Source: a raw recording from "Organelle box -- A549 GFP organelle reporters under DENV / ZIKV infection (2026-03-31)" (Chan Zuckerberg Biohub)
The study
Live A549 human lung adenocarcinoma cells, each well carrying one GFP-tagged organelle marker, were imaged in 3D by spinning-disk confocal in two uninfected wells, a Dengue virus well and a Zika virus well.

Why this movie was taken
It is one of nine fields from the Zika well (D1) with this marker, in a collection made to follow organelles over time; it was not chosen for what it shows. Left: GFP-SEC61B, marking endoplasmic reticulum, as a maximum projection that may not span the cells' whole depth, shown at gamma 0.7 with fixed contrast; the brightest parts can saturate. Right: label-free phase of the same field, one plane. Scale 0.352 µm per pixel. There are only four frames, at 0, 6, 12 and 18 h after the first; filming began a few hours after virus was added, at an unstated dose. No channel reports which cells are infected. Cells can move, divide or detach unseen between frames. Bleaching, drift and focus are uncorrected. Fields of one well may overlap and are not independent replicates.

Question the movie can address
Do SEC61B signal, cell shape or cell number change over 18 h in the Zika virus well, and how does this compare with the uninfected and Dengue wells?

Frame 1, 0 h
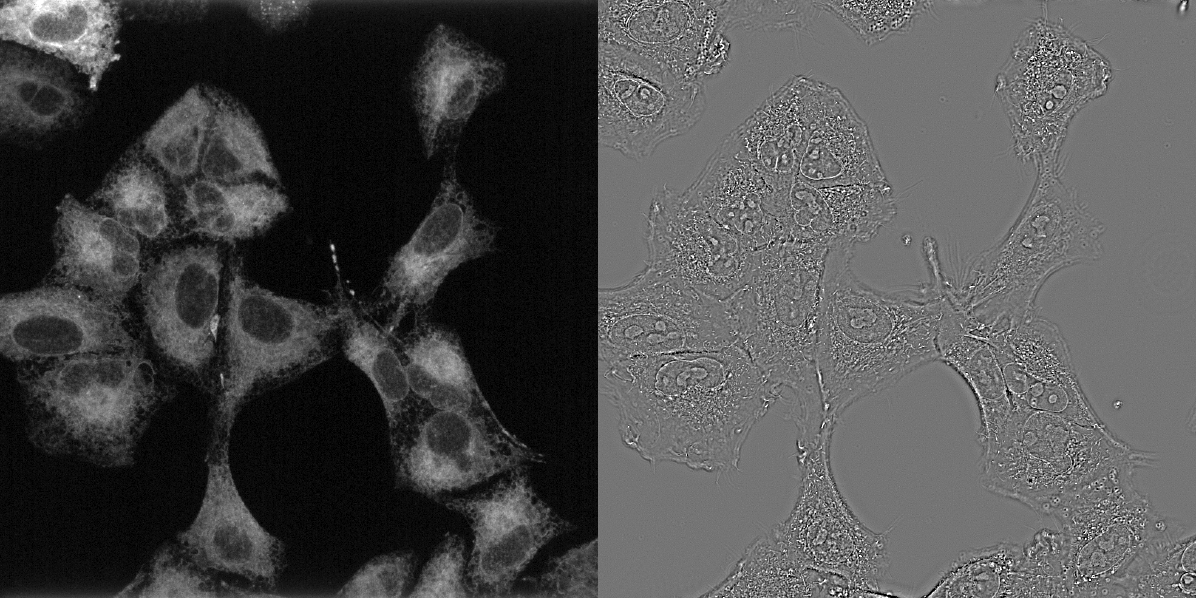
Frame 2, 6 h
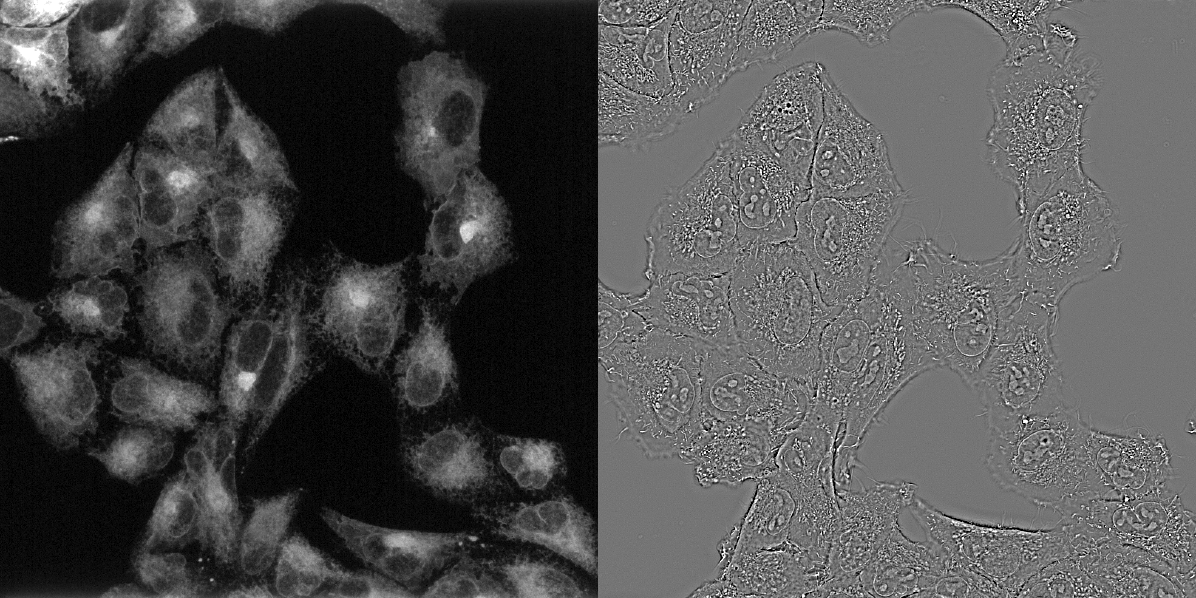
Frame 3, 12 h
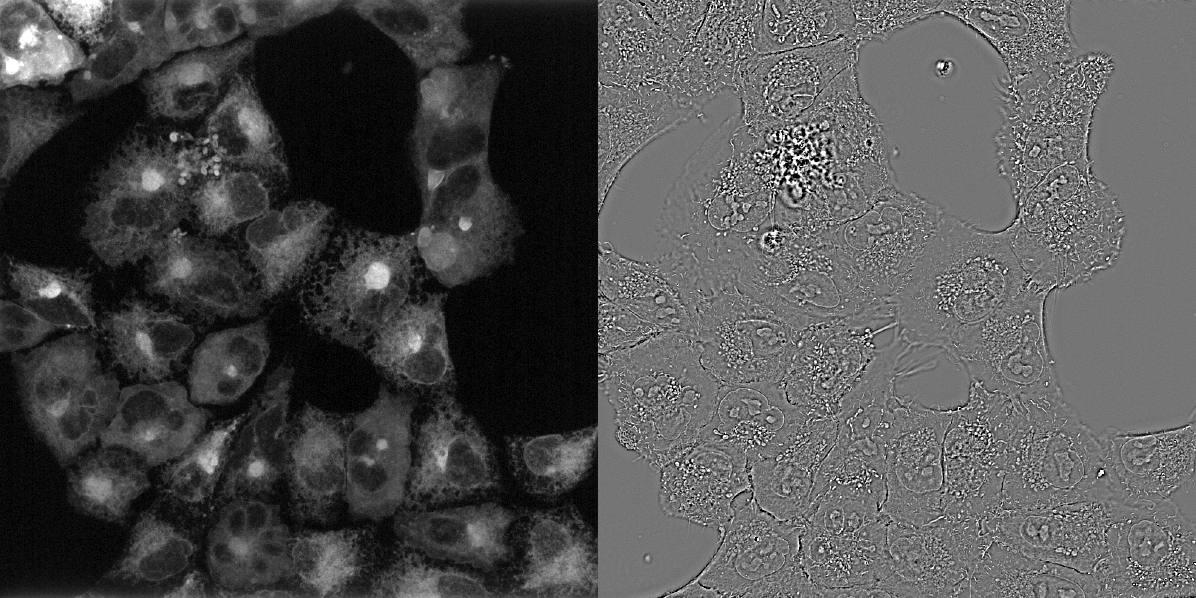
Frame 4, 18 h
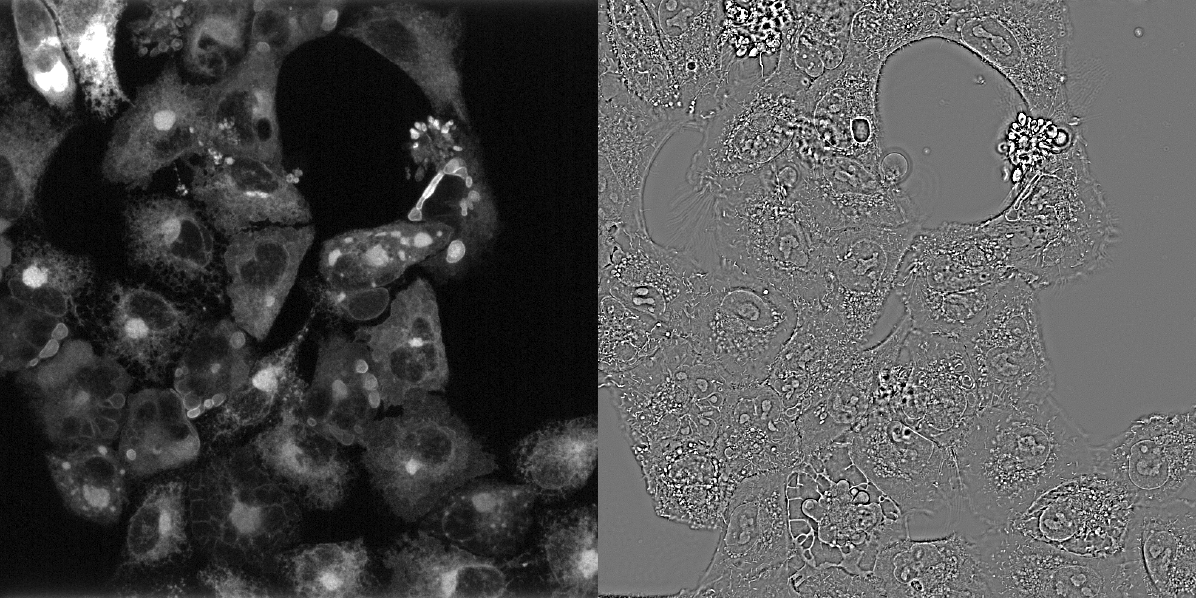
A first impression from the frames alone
Possible order in one place: compact mass, then smooth ER with rim-bright bodies, then fragmentation. Beside the gap, a cell at 6 h carries a compact juxtanuclear mass and its upper neighbour already looks rather even. At 12 h the cells occupying this strip have smooth ER, and two hold rim-bright bodies. At 18 h the same strip holds a refractile cluster with SEC61B beads, a bright rod and more bright bodies. The place-by-place sequence suggests that smooth ER with rim-bright bodies may come late and precede death. Cells can move or be replaced during six hours, so identity is inferred.

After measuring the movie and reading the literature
Even ER and bright bodies, sometimes before break-up
In one well given Zika virus, some cells lost their lacy endoplasmic reticulum and gained bright bodies; three of ten such cells had broken up six hours later and seven had not, and in the strip first noticed the cell that broke up was probably the neighbour of the one that had shown the compact mass.

The tests this claim most needs cannot be run here: continuous tracking, an infection marker, a death marker, and a z-stack. What follows rests on position at 6 h intervals.

The strip holds two cells. At 6 h the lower has a compact juxtanuclear SEC61B mass; the upper is already rather even, with a small bright spot. At 12 h the lower has a smaller mass and two pale bodies. At 18 h a refractile cluster with beads lies where the upper cell was, while the lower cell is attached, with a visible nucleus, and carries a double-walled rod and bodies. So the first reader's sequence probably joins two neighbours: the mass and bodies belong to the cell that is intact at the last frame.

Measurements support it in part. The upper cell's texture fell from 0.233 to 0.080, near featureless cells, but the lower cell did not become more even after 6 h (0.136, 0.147, 0.132). In the lower cell the share of signal in bright structures rose from 0.24 to 0.66 between 12 and 18 h as the diffuse median halved. The large 12 h disc has no rim. Field-wide evenness falls in Zika fields and is higher in the uninfected one, and texture did not classify cells.

I then followed 97 sites from 12 to 18 h in four Zika fields of one well. Of ten even cells with bodies, sheets or a lobe, three fragmented and seven were intact; two more were lost. One of ten many-droplet cells fragmented. None was recognised at the other sites, some poorly matched. The excess (3 of 10 against 1 of 87) is unblinded and post hoc; without the main field it is 2 of 8 against 1 of 64. Several clusters have no known predecessor. The state therefore does not foretell death within 6 h for most cells, though a raised risk is not excluded.

Comparable bodies were not seen in the one uninfected or one Dengue field opened, but the Dengue field has a refractile cluster, so break-up is not specific to Zika. Maximum projection could give some of the evenness and rims.

The record reports nothing on this. The mass matches the known Zika viroplasm (PMC8699624), and ER vacuoles before paraptosis-like death are known (PMC6971992). What may be new is the even ER with filled or double-walled bodies; I did not find it in the passages read. Cause and mechanism are untested.

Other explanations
1. Two neighbours joined into one sequence (80% for this strip). For: the lower cell had the mass and is intact at 18 h; the upper had only a small spot and its place holds the cluster. Against: identity is by position only.
2. Cluster is drifted debris and the upper cell moved off (15-20%). For: debris lies over intact cells elsewhere. Against: the upper cell's nucleus is not seen at its place at 18 h.
3. Parallel fates, not ordered stages (35%). For: a many-droplet cell also broke up, and lacy mass cells persist to 18 h (ZIKV_6). Against: lacy cells with masses became even by 12 h or 18 h in ZIKV_4 and the main field.
4. Late general cytopathic change with break-up unrelated to ER state (35%). For: 7 of 10 intact; untraced clusters; Dengue has a cluster without these bodies; swollen cells with bright outlines in phase include lacy and droplet cells. Against: 3 of the 4 traced break-ups were in this class.
5. Known Zika ER vacuolation with paraptosis-like death as the sole account (25%). For: rod and some bodies are outlined in phase. Against: many bodies are filled with signal.
6. Reporter-induced organised smooth ER (10% alone). Against: no such bodies in one uninfected field. Virus may enhance it; not tested.
7. Evenness as ordinary variation. Supported for evenness alone: even uninfected cells exist (0.084).
8. Projection. A maximum projection flattens overlapping layers, can make thick or rounded cells look even, gives rims to hollow bodies and superimposes debris on living cells. It could produce part of the evenness and some rims; it would not easily make the rod, which phase outlines too, or the refractile cluster. No z-stack was available to test it. Only four frames and unmarked cells leave 6 h gaps. Saturation is few pixels.

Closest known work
Nearest opened, for the mass: PMC8699624 (passages). In SNB19 cells Zika condenses ER into a compact juxtanuclear viroplasm (23% of infected cells at 12 h, 79% at 24 h), Dengue more slowly. Same: the mass. Differs: no later even ER, bodies or break-up in the passages read.
Nearest opened, for ER change before death: PMC6971992 (review, passages), which summarises Monel 2017 (not opened): ER-derived vacuoles, then paraptosis-like death. Differs: vacuoles, not filled or double-walled bodies with loss of lace.
PMC10754076 (passages): live growth and merging of ER clusters into a perinuclear compartment, about 16-28 h after infection. My search words for death, collapse and sheets returned no passage.
PMC7708840 (passages): Sec61b-GFP, fixed U87 cells at 48 h, dense crescent overlapping dsRNA. Same marker; no sequence or death.
PMC7508361 (passages): Zika vacuolation and caspase-independent death in myoblasts.
PMC5915449 (passages): Zika factories and particle arrays in distended ER by EM; cytopathic effects by 72 h.
PMC7349056 (abstract only): virus-induced death in A549 cells.
Left as possibly new: even ER with filled or double-walled SEC61B bodies as a state distinct from the mass, and its 3 of 10 break-ups in 6 h.

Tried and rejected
Field-wide share of even ER: falls in Zika fields, stays higher in the uninfected field; does not isolate the cells. Finer texture measure: noise-dominated in dim cells. Texture at 97 sites as an objective classifier: classes overlap, so not used. Thresholded mass area: picks up ordinary perinuclear ER at 0 h and merges objects at 6 and 18 h. Phase-variance area as a death count: rises in main 14629 to 82790 px but is 48012 px in the uninfected field at 0 h, so it also reports cell cover. Not possible here: continuous tracking, infection marker, death dye, z-stack, blinded scoring, independent wells.

